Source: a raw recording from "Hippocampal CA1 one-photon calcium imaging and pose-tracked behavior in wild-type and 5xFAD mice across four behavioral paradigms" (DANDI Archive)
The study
A shared dataset of one-photon miniscope calcium imaging from dorsal hippocampal CA1 in freely moving wild-type and 5xFAD (Alzheimer's model) mice, in open fields and a contextual fear task, for asking how CA1 cells represent place, movement, objects and context.

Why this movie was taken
It is one of many recordings, not chosen for its content. F12, a male 5xFAD mouse aged 11 months, is on its first 5-min exposure to the chamber, a week before any shock or injection in this task; its MK-801 label refers to that later treatment. GCaMP6s brightens as calcium rises in active neurons. Left: fluorescence at fixed contrast. Right: local dF/F above each pixel's 30th percentile, diffuse background removed, black 0 to white +27.8%; field-wide changes show only on the left. The clip covers 0-59.43 s, from 209 s into the session, in 178 frames about 0.34 s apart, each averaging 10 raw frames, so faster events blur. Motion-corrected; 2.5 µm per pixel. Behaviour is not shown: freezing was scored at 0.0-2.8, 4.2-5.3, 7.0-9.1, 34.2-35.6 and 58.9-59.4 s; the body motion index is highest at 14-16 s.

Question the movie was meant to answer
Which CA1 cells become active, when and where, as the mouse explores, and does activity vary with movement or freezing?

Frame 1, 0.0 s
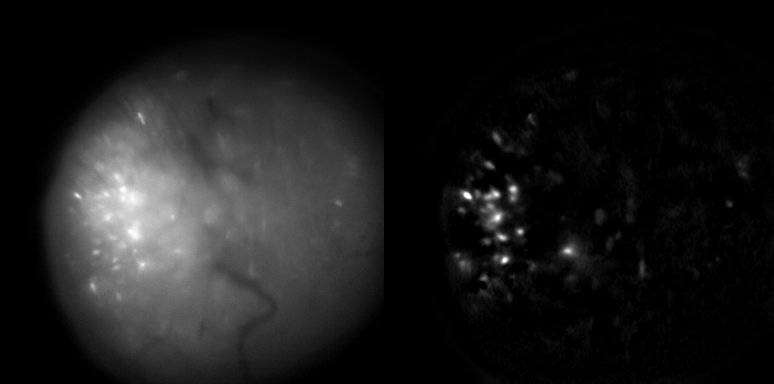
CA1 cells, mostly pyramidal neurons packed in a thin sheet in the dorsal hippocampus, are being watched through GCaMP6s while a mouse meets a new chamber. The CAG promoter is not neuron-specific and can also label astrocytes (PMC8426581), so some sources may be other cell types. In CA1 generally, entorhinal and CA3 inputs excite pyramidal cells while local interneurons restrain them, so only a minority fires at a time. Place cells often fire in bursts, and each burst admits calcium through voltage-gated channels. GCaMP6s reports that calcium with a decay of about a second or more, so brightness trails spiking. Amyloid pathology in this 11-month-old 5xFAD mouse might alter excitability, but one animal cannot show that.

The mouse is scored as freezing, yet the network is not silent: roughly a dozen compact, soma-sized spots stand well above their own baselines, mostly in one cluster, with one more active source, wrapped in a diffuse halo, lying apart toward the dark vessel, where haemoglobin absorbs light. The halo probably means a deeper or out-of-focus cell. The cluster also has the highest raw fluorescence, so better expression or focus there may explain why active cells seem concentrated. From a single frame, calcium could be rising, or decaying from spikes fired before this moment.

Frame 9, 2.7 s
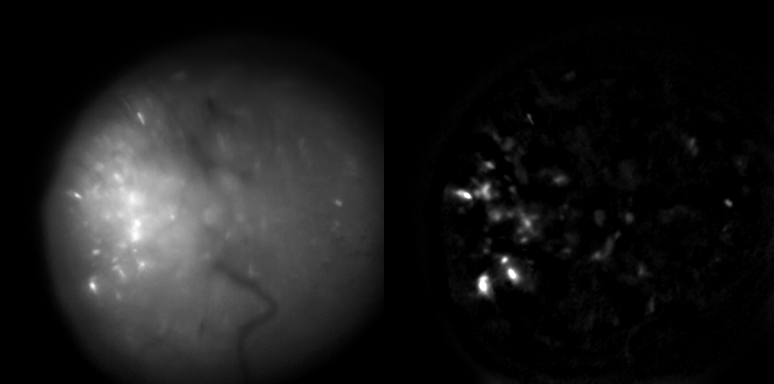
The active set of CA1 cells turns over within about three seconds while the mouse is still scored as freezing, so locomotion is not needed for these cells to fire. The isolated cell near the vessel fades over the first second or so, which settles that its calcium was decaying from earlier spikes. A cell at one end of the cluster switches on by 1.0 s, then dims progressively, as expected when a brief burst stops and calcium is pumped out and buffered.

At the opposite end, one cell climbs gradually from about 1.0 s, suggesting repeated spiking, while its neighbour brightens sharply between 1.7 and 2.4 s. Another cell at the cluster's outer edge stays bright throughout. These staggered onsets argue against one synchronous population burst. Ripple-associated reactivation during immobility is possible, but unresolvable here. The joint dimming and smearing of several mid-cluster spots by 2.4 s may partly reflect tissue or focus shift.

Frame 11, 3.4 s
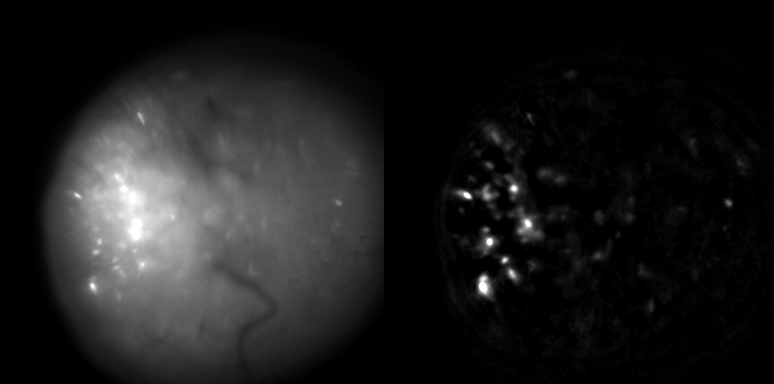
CA1 recruits three cells in sequence around the end of the first scored freezing bout at 2.8 s, but the first starts before it. The mid-cluster cell emerges from a diffuse patch between 2.0 and 2.7 s, while the mouse is still freezing, and becomes a compact bright spot by 3.0 s. A cell toward the cluster's vessel-side end goes from nearly dark to very bright between 2.7 and 3.0 s, and a third does so by 3.4 s. The two steep rises fit short spike bursts opening voltage-gated calcium channels; the slower one suggests repeated spiking, or an out-of-focus neighbour adding to it. The cell that had brightened sharply by 2.4 s is now fading, probably because its firing has stopped or slowed, while its neighbour at that end and the outer-edge cell remain high, consistent with continued spiking.

Raw fluorescence rises by about 8% from 2.7 to 3.4 s across the whole field, not only in the cluster, as the bout ends. That breadth points to summed neuropil activity, arousal or blood-volume changes rather than these few cells. The later onsets could reflect movement-related input as freezing ends, but one transition cannot separate that from chance.

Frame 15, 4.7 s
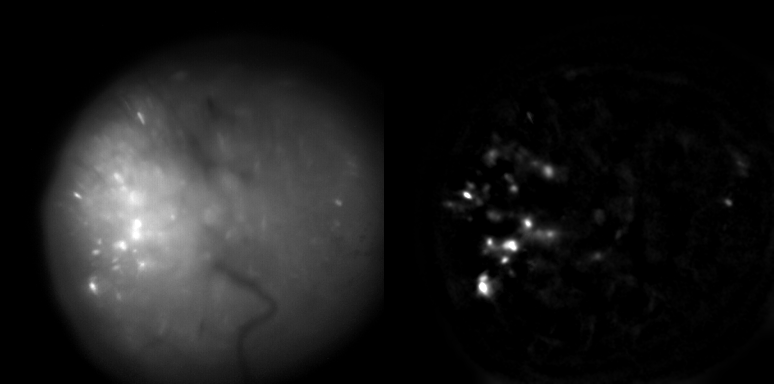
A new strong calcium rise recruits another CA1 site during the brief non-freezing gap: between two already active cells near the cluster's vessel-side end, a site beginning to brighten at 3.7 s is among the brightest by 4.0 s and stays high to 4.7 s. Its two-lobed shape suggests two adjacent cells, or one soma with out-of-focus signal. Such a fast rise and plateau fit a burst, with slow GCaMP6s decay or continued spiking sustaining brightness after freezing resumes at 4.2 s.

A softer source beyond the cluster's inner edge rises with it by 4.0 s, while a blurred patch beside the mid-cluster cell strengthens at 4.4-4.7 s, so recruitment does not simply stop with movement. Meanwhile, the cell fading earlier nearly reaches baseline and two others dim, consistent with calcium clearance. The outer-edge and endmost cells remain bright. Raw fluorescence, at a peak at 4.0 s, falls by about a tenth by 4.7 s as freezing resumes, and it does so over the whole field. Lower summed neuropil activity or a haemodynamic change with behavioural state could do this; the bright cells do not follow it.

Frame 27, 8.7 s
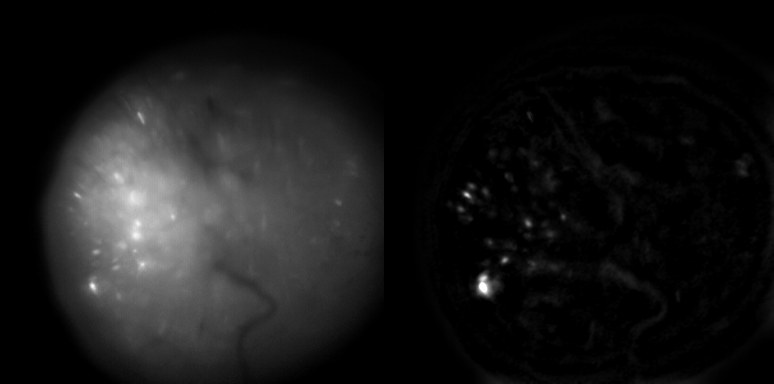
A local group of CA1 cells becomes active together while most earlier participants fall quiet. Around the persistently bright outer-edge cell, several neighbours are faint at 6.0 s, brighten together by 6.7 s and stand out as separate spots by 7.4 s, then fade. Shared excitatory drive could recruit them, although a deeper cell's scattered light may add to the early haze; CA1 place cells are not generally arranged by place-field location. The rise starts before freezing resumes at 7.0 s and fades during it, so freezing onset did not trigger it.

Meanwhile the two-lobed site and the inner soft source lose most of their signal by about 6 s, consistent with calcium clearance after firing slows. One cell beside the two-lobed site fades, then flares again at 7.4 s, during freezing, suggesting a second burst. The endmost cell stays bright throughout, so either repeated firing or persistently high calcium is likely.

During this freezing bout raw fluorescence sinks across the whole field by about a tenth, from 7.1 to 8.7 s, as it did at the previous bout. The vessel outline emerging by 8.7 s belongs to this field-wide change: it is not neuronal, and haemodynamics or background subtraction probably causes it.

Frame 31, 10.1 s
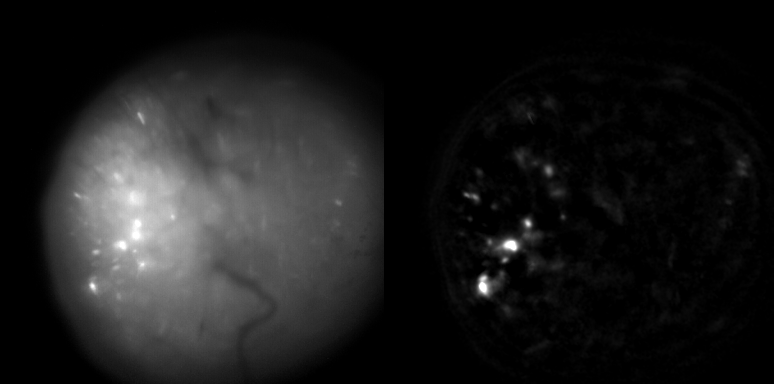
CA1 re-activates a pair of sources just after the mouse stops freezing at 9.1 s. The active set barely changes until 9.4 s. Then the two-lobed site between the endmost and mid-cluster cells, which fired at 4.0 s and had almost gone dark, brightens by 9.7 s and by 10.1 s rivals the endmost cell. Its shape and position match the earlier event, so this is the same cell or pair of cells firing again. It also stands out in raw fluorescence, so background subtraction did not create it.

Over the same step the soft source beyond the inner edge, which also rose at 4.0 s, brightens again with softer patches near it. Two separated sources firing together twice suggests shared input, and both times the mouse had recently stopped freezing; two coincidences cannot establish that link, and cells were also recruited during freezing. The outer-edge group keeps fading, except for one weak spot. The endmost cell remains high.

Raw fluorescence recovers across the whole field, by about 14% from 9.1 to 10.1 s, as movement resumes, and the vessel outline fades with it, supporting a non-neuronal origin for the outline.

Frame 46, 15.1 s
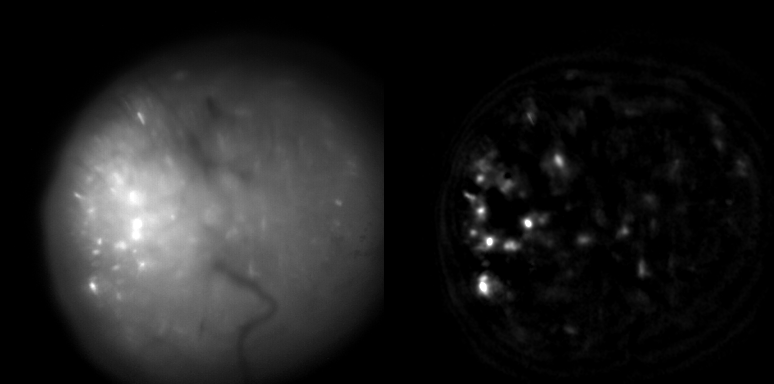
CA1 activity passes from one cell to another, then broadens as the mouse moves most vigorously. The site recruited at 10.1 s dims by 10.7 s and is nearly gone by 11.8 s, as expected if a brief burst ended and calcium was cleared. Meanwhile the mid-cluster cell climbs to a strong signal by 11.8 s and stays high through 14.1 s, so it probably kept firing; its close neighbour flares at 13.4 s and is already fading by 14.1 s.

By 15.1 s, within the high-motion period, several outer-edge cells, a cell on the inner side and weaker sources beyond the cluster have brightened, and the site recruited earlier has partly returned. Movement-related or changing spatial input could recruit this dispersed set, but several raw spots also look sharper, so a focus shift may contribute. The mid-cluster cell's dimming argues against a uniform gain in activity, and the endmost cell stays bright throughout, so its signal does not follow movement.

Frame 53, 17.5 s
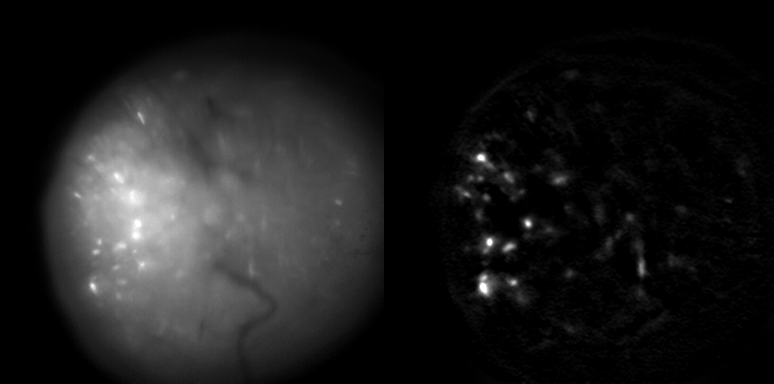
CA1 activity stays broad as movement falls from its peak, gains one strong new burst, and then shifts to other cells. A source between the endmost and mid-cluster cells surges between 15.4 and 15.8 s, stays intense at 16.1 s, and fades through 17.5 s. Its raw signal follows the same course, and the fast rise and slower fall fit a burst followed by calcium clearance and GCaMP6s decay. It overlaps the two-lobed site that fired near 4 and 10 s, but it is elongated along a different axis and centred about 7 µm away, while the tissue moved by roughly 1 µm or less. It is therefore probably a neighbouring cell, not a third burst of the same one.

The cell beside it toward the outer edge also stays strong through 17.5 s, as does the endmost cell, and the mid-cluster cell only weakens, so reduced movement does not quiet the network. Several outer-edge cells and the inner-side cell meanwhile fade. At 17.5 s, a cell at the opposite end of the cluster from the endmost cell flares, with a weaker spot appearing beside the endmost cell. Their near-simultaneous onset could reflect shared input or a new position or behaviour, but a shift in focus may contribute: other raw spots there sharpen too.

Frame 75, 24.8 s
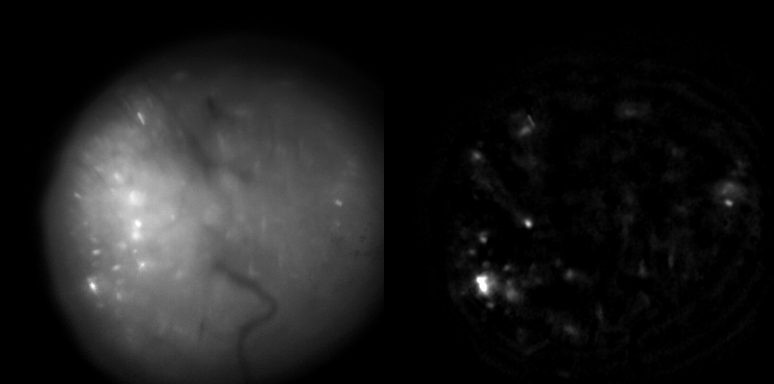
CA1 activity passes through a series of small cell groups, then contracts to a few sources, although no freezing is scored here. The opposite-end cell fades after 18.8 s, neighbours at the outer edge brighten by 18.8 s, and an inner-side cell peaks near 19.8 s. The two-lobed site between the endmost and mid-cluster cells then fires again, just after its outer-side neighbour, bright from 20.5 to 21.5 s and much dimmer by 22.5 s. Its shape and position match the bursts near 4 and 10 s, not the adjacent source of 16 s. This third rise could reflect a recurring position or behaviour, or burst-prone excitability; without position data these cannot be separated.

The mid-cluster cell recovers from a low near 20 s to a peak at 23.5 s, implying renewed firing. By 24.8 s most cluster cells are near baseline, so quiet does not require freezing. The endmost cell stays bright, and a lobe beside it strengthens, probably a neighbour. Across the field, a compact cell has brightened slowly since about 18 s, and a diffuse halo now appears beside it, perhaps from a deeper active neighbour. The vessel-like streaks have faded on their own slow course, unlike the bursts.

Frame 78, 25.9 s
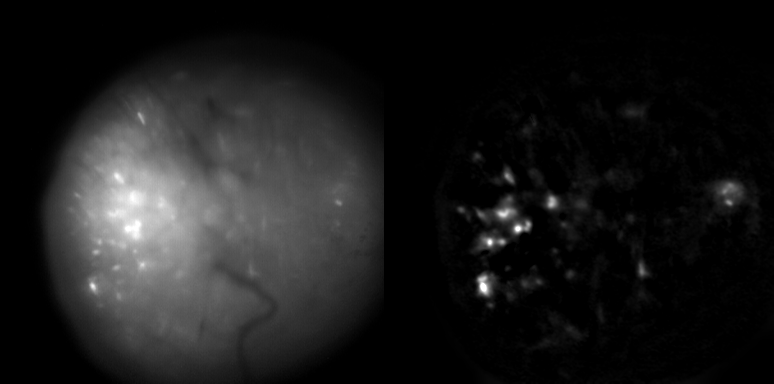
A local group of CA1 cells fires nearly together, abruptly ending the lull, and recruitment spreads within about 0.7 s. Little changes until 25.2 s. By 25.5 s, the mid-cluster area lights up as a patchy glow, including a neighbour beside the mid-cluster cell. By 25.9 s that neighbour is among the brightest sources, and further cells have joined toward the endmost cell, on the inner side and toward the opposite end. Such steep rises fit spike bursts driven by shared excitatory input, perhaps with brief release from inhibition. A spatial or behavioural cue or a ripple-related event is possible, but neither can be identified here.

Raw fluorescence also rises, both in individual spots and diffusely over the cluster, as summed neuropil and out-of-focus activity could produce. Refocusing may sharpen some spots, but the staggered onsets and nearly unchanged endmost cell argue against it as the sole cause. Outside the cluster, an elongated source near the vessel brightens from 25.2 s, while the cell across the field stays active, so the surge is not field-wide.

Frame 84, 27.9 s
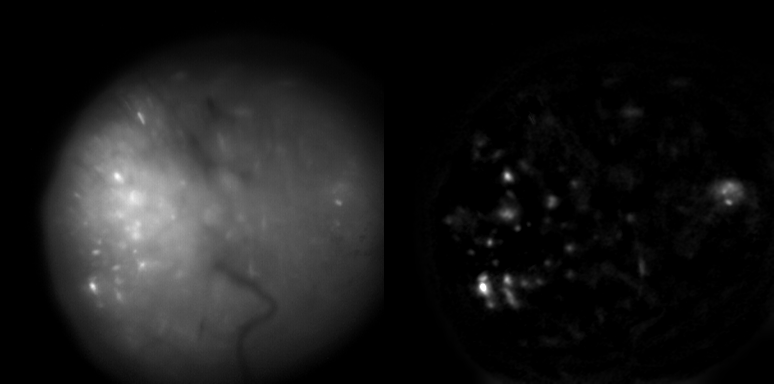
The CA1 surge peaks by about 26.2 s and then contracts as activity persists at both ends of the cluster. The mid-cluster neighbour falls to little more than half by 26.9 s and is weak by 27.9 s, and the other early bright sites follow, as expected if their bursts ended and calcium was cleared; feedback inhibition by local interneurons could help end such a burst, but they are not seen here. Diffuse raw fluorescence falls too, over the whole field as well as the cluster, so reduced summed neuropil activity or a haemodynamic change may both contribute.

A cell toward the opposite end joined the surge by 25.9 s but keeps climbing, peaks at 26.5-27.2 s and fades slowly, while elongated sources beside the endmost cell emerge only at 26.5 s, strengthen to about 27 s and persist. The staggered peaks suggest sequential recruitment or longer firing in some cells, although several small spots sharpen at 26.5 s, so a focus shift may contribute. The elongated source near the vessel weakens, whereas the endmost cell and the source across the field stay bright, apparently independent of the surge.

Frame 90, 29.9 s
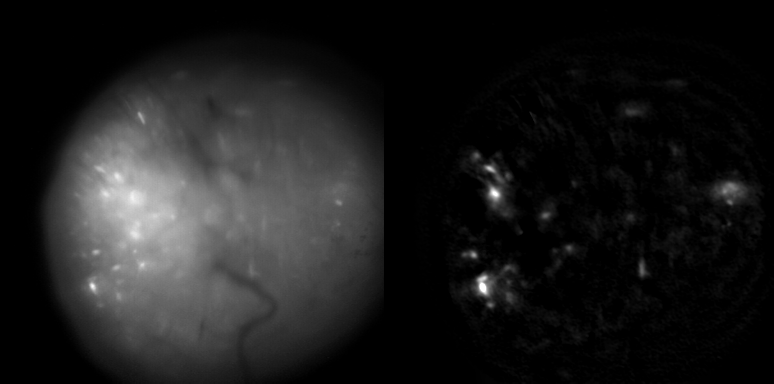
CA1 activity moves to new cells near the opposite end of the cluster from the endmost cell as the last participants in the surge fall quiet. The cell that flared there at 26.5 s holds until about 28.5 s and then fades. A neighbour closer to the mid-cluster, dark until 29.2 s, switches on by 29.5 s and is stronger by 29.9 s, together with an elongated source beside it. This rise within one or two frames fits fresh spike bursts in adjacent cells, perhaps sharing input. The same sources brighten in raw fluorescence, although streaky smearing suggests that tissue or focus shift adds to their shape.

The elongated sources beside the endmost cell and the diffuse mid-cluster patch lose signal from about 28.9 s, consistent with calcium clearance. A compact pair at the outer edge appears by 29.5 s, and the elongated source near the vessel strengthens again from 28.5-28.9 s. The endmost cell stays bright throughout. No freezing is scored here, so this turnover needs no freezing transition.

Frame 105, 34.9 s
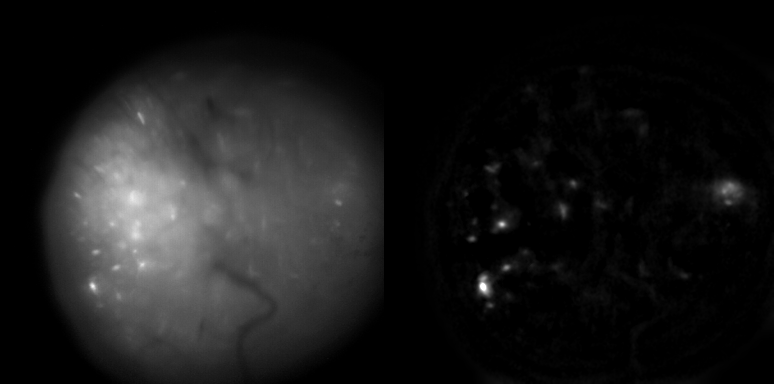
CA1 activity spreads from the opposite-end cells through the inner side to the outer edge, then contracts as freezing approaches. As the opposite-end cell dims, an elongated inner-side source brightens by 30.9 s; by 31.6 s a compact spot next to it dominates. The two lie about 35 µm apart and the tissue moved by no more than 2 µm, so the spot is a second cell. It softens and fades while weaker sources join around 32.2 s. An outer-edge cell jumps at 31.6 s, sags by 32.6 s and rises again to a higher peak at 33.2-33.6 s, which suggests two bursts; it has lost more than half its signal by 34.6 s.

Most participants are therefore already losing calcium when freezing is scored at 34.2 s. Because GCaMP6s trails spiking, their firing probably slowed before that, perhaps with deceleration or changing spatial input. Raw fluorescence then drops across the whole field, by about 7% from 34.3 to 34.9 s, as in the earlier bouts. Yet one cell between the outer edge and mid-cluster switches on by 34.6 s and is brighter at 34.9 s, so freezing does not silence CA1. The endmost cell and the source across the field stay bright, whereas the elongated source near the vessel, strong at 32.2 s, fades.

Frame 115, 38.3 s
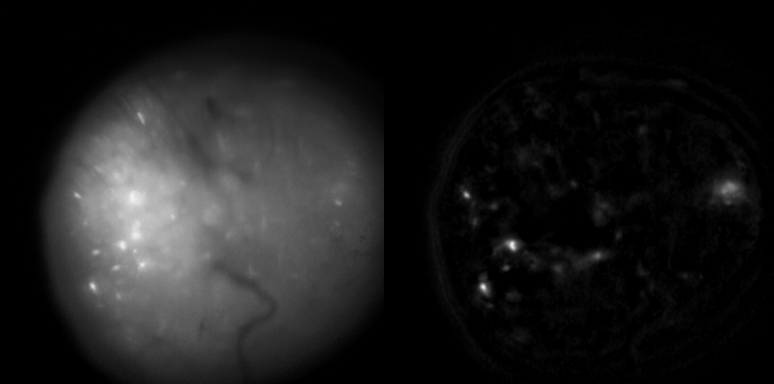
CA1 activity turns over after freezing ends, dwindles to its lowest extent so far at 37.6 s, and then restarts in other cells. The cell that switched on at 34.6-34.9 s is already dimming at 35.6 s, so its burst was brief. About a second after freezing ends, by 36.6 s, a nearby cell toward the outer edge flares with weaker spots toward the opposite end. Most of these fade by 37.6 s, consistent with calcium clearance after firing stops. The near-silence comes two seconds after freezing, while whole-field raw fluorescence is already recovering from its low at 35.3 s, so the two do not move together.

By 38.3 s a compact site between the endmost and mid-cluster cells, barely visible at 37.6 s, becomes the brightest of the new sources, also standing out in raw fluorescence. Its position and shape match the site that burst near 4, 10 and 21 s, which favours a recurring input or a burst-prone cell after some 14 s of silence. An outer-edge cell joins abruptly, while a source near the vessel builds gradually from 37.3 s, so they do not share one onset. The endmost cell remains active but weakens. Across the field the halo stays bright, though the compact cell beside it has dimmed.

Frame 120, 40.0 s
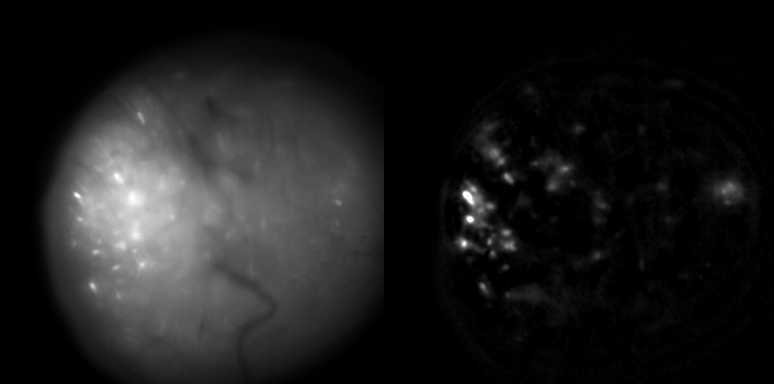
CA1 recruits successive cells along the cluster's outer edge, then activity broadens within one frame interval, with no freezing scored. The outer-edge cell that joined at 38.3 s keeps brightening to 40.0 s, which suggests repeated spiking. The compact site between the endmost and mid-cluster cells peaks near 38.6 s as a neighbour switches on. Both fade from about 39.3 s, consistent with calcium clearance after short bursts.

Toward the opposite end, a diffuse source with a sharper lobe emerges at 38.9 s, peaks near 39.3 s and then weakens; it is probably a deeper cell plus a neighbour. Two more outer-edge cells rise steeply at 39.6 s. By 40.0 s, haze and small spots surround that group, and separate inner-side sources have joined. Shared drive along a changing route or behaviour could explain this, although a focus shift may add to the last step. The endmost cell has dimmed markedly while its neighbours brighten, so its long-lasting signal is not fixed.

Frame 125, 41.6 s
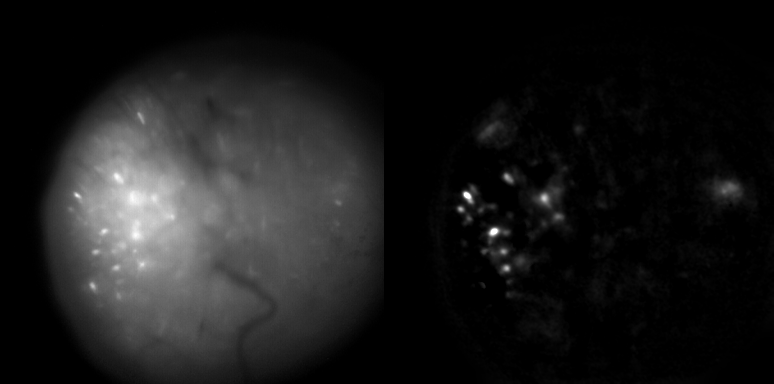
CA1 activity peaks along the cluster's outer edge, then passes to cells nearer the endmost cell and on the inner side, with no freezing scored. Around the brightest outer-edge cell, haze and several neighbours reach a maximum at 40.3 s and shrink to a few compact spots by 41.6 s, as expected when a group stops bursting and calcium is cleared. That cell itself stays strong, so it probably kept firing.

Between this group and the endmost cell, a site weak at 41.0 s brightens sharply by 41.3 s and is among the strongest sources by 41.6 s, with two lesser spots closer to the endmost cell. Its raw signal rises too. On the inner side, a diffuse source fades as a compact spot beside it emerges, probably another cell, although a tissue shift could sharpen it. This staggered handover fits changing spatial or behavioural input.

The endmost cell has almost dropped out of the baseline-corrected signal, but in raw fluorescence it still stands at about two-thirds of its long plateau. It has been sinking slowly since about 35 s, far more slowly than GCaMP6s clears after a burst, so its calcium is probably declining gradually rather than switching off. Across the field the halo persists while the compact cell beside it has nearly faded.

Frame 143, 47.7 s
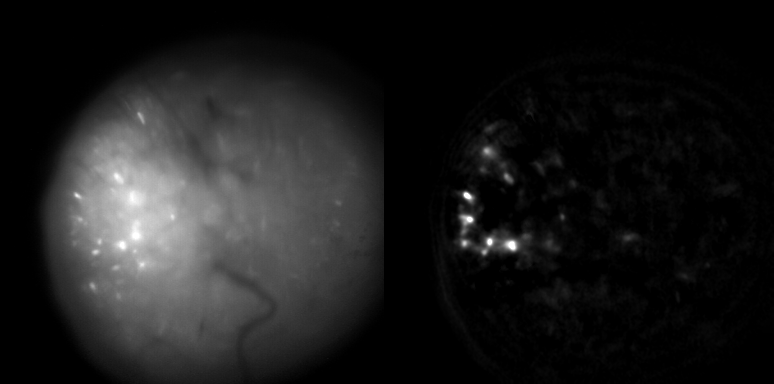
CA1 fires a second outer-edge burst at about 43 s, quietens, and then two inner sites burst near 47.7 s. Two outer-edge cells that had fallen nearly dark by 42.3 s rise together at 42.6 s and peak at 43.0-44.3 s, with a cell nearer the endmost cell. The strong site between the outer edge and the endmost cell, fading at 43.0 s, brightens again at 43.3 s. Joint firing of much the same group as at 40-41 s suggests that a shared input has returned. Most have dimmed by 46 s, consistent with calcium clearance, although the brightest outer-edge cell stays high throughout. The inner-side source fades by 43.6 s as a soft source beside it flares at 44.0 s. The halo across the field sinks from about 42 s and is nearly lost by 47.7 s, without any scored freezing.

The outer-edge pair rises again by 47.3 s. By 47.7 s two compact inner cells flare within a shared haze: one has been climbing since 47.0 s, while the other jumps within one frame, also in raw fluorescence, and matches the recurrent burster of 4, 10, 21 and 38 s. A new spot appears toward the opposite end, though rings at the field margin suggest some tissue shift. Recruitment was thus staggered over about 0.7 s.

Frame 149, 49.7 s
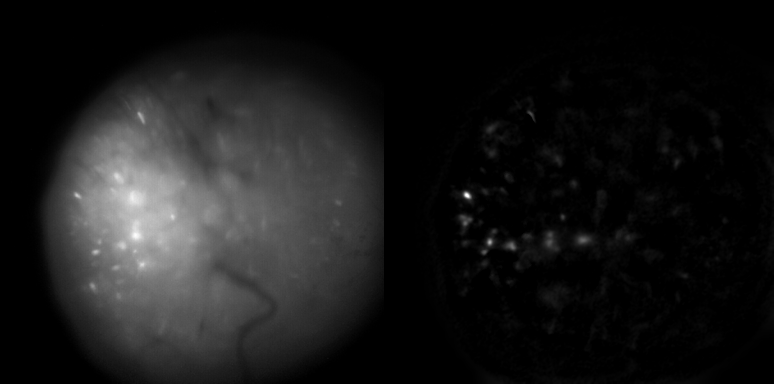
CA1 activity leaves the two inner sites that burst together and moves to weaker, more diffuse sources beyond the cluster's inner edge, with no freezing scored. The recurrent burster holds to 48.0 s and then declines over the next two seconds; its partner stays high slightly longer and falls to 49.7 s. An outer-edge neighbour and the source toward the opposite end dim as well, the neighbour fastest. These gradual, unequal declines fit calcium clearance after bursts that ended at different times, and need no tissue shift.

The handover includes fresh firing. At 48.4 s a small spot beside the partner lights up within one frame; it is the site that burst at 41 and 43 s, so it is a cell firing again as its neighbours fade. By 49.0 s a separate soft source, which also rose at about 14.4 s, brightens beyond the inner edge, and both it and a patch between it and the cluster are strongest near 49.4 s. Their blur suggests deeper cells, perhaps sharing new spatial or behavioural input. The brightest outer-edge cell is only beginning to weaken, so its probable continued firing is independent of this handover.

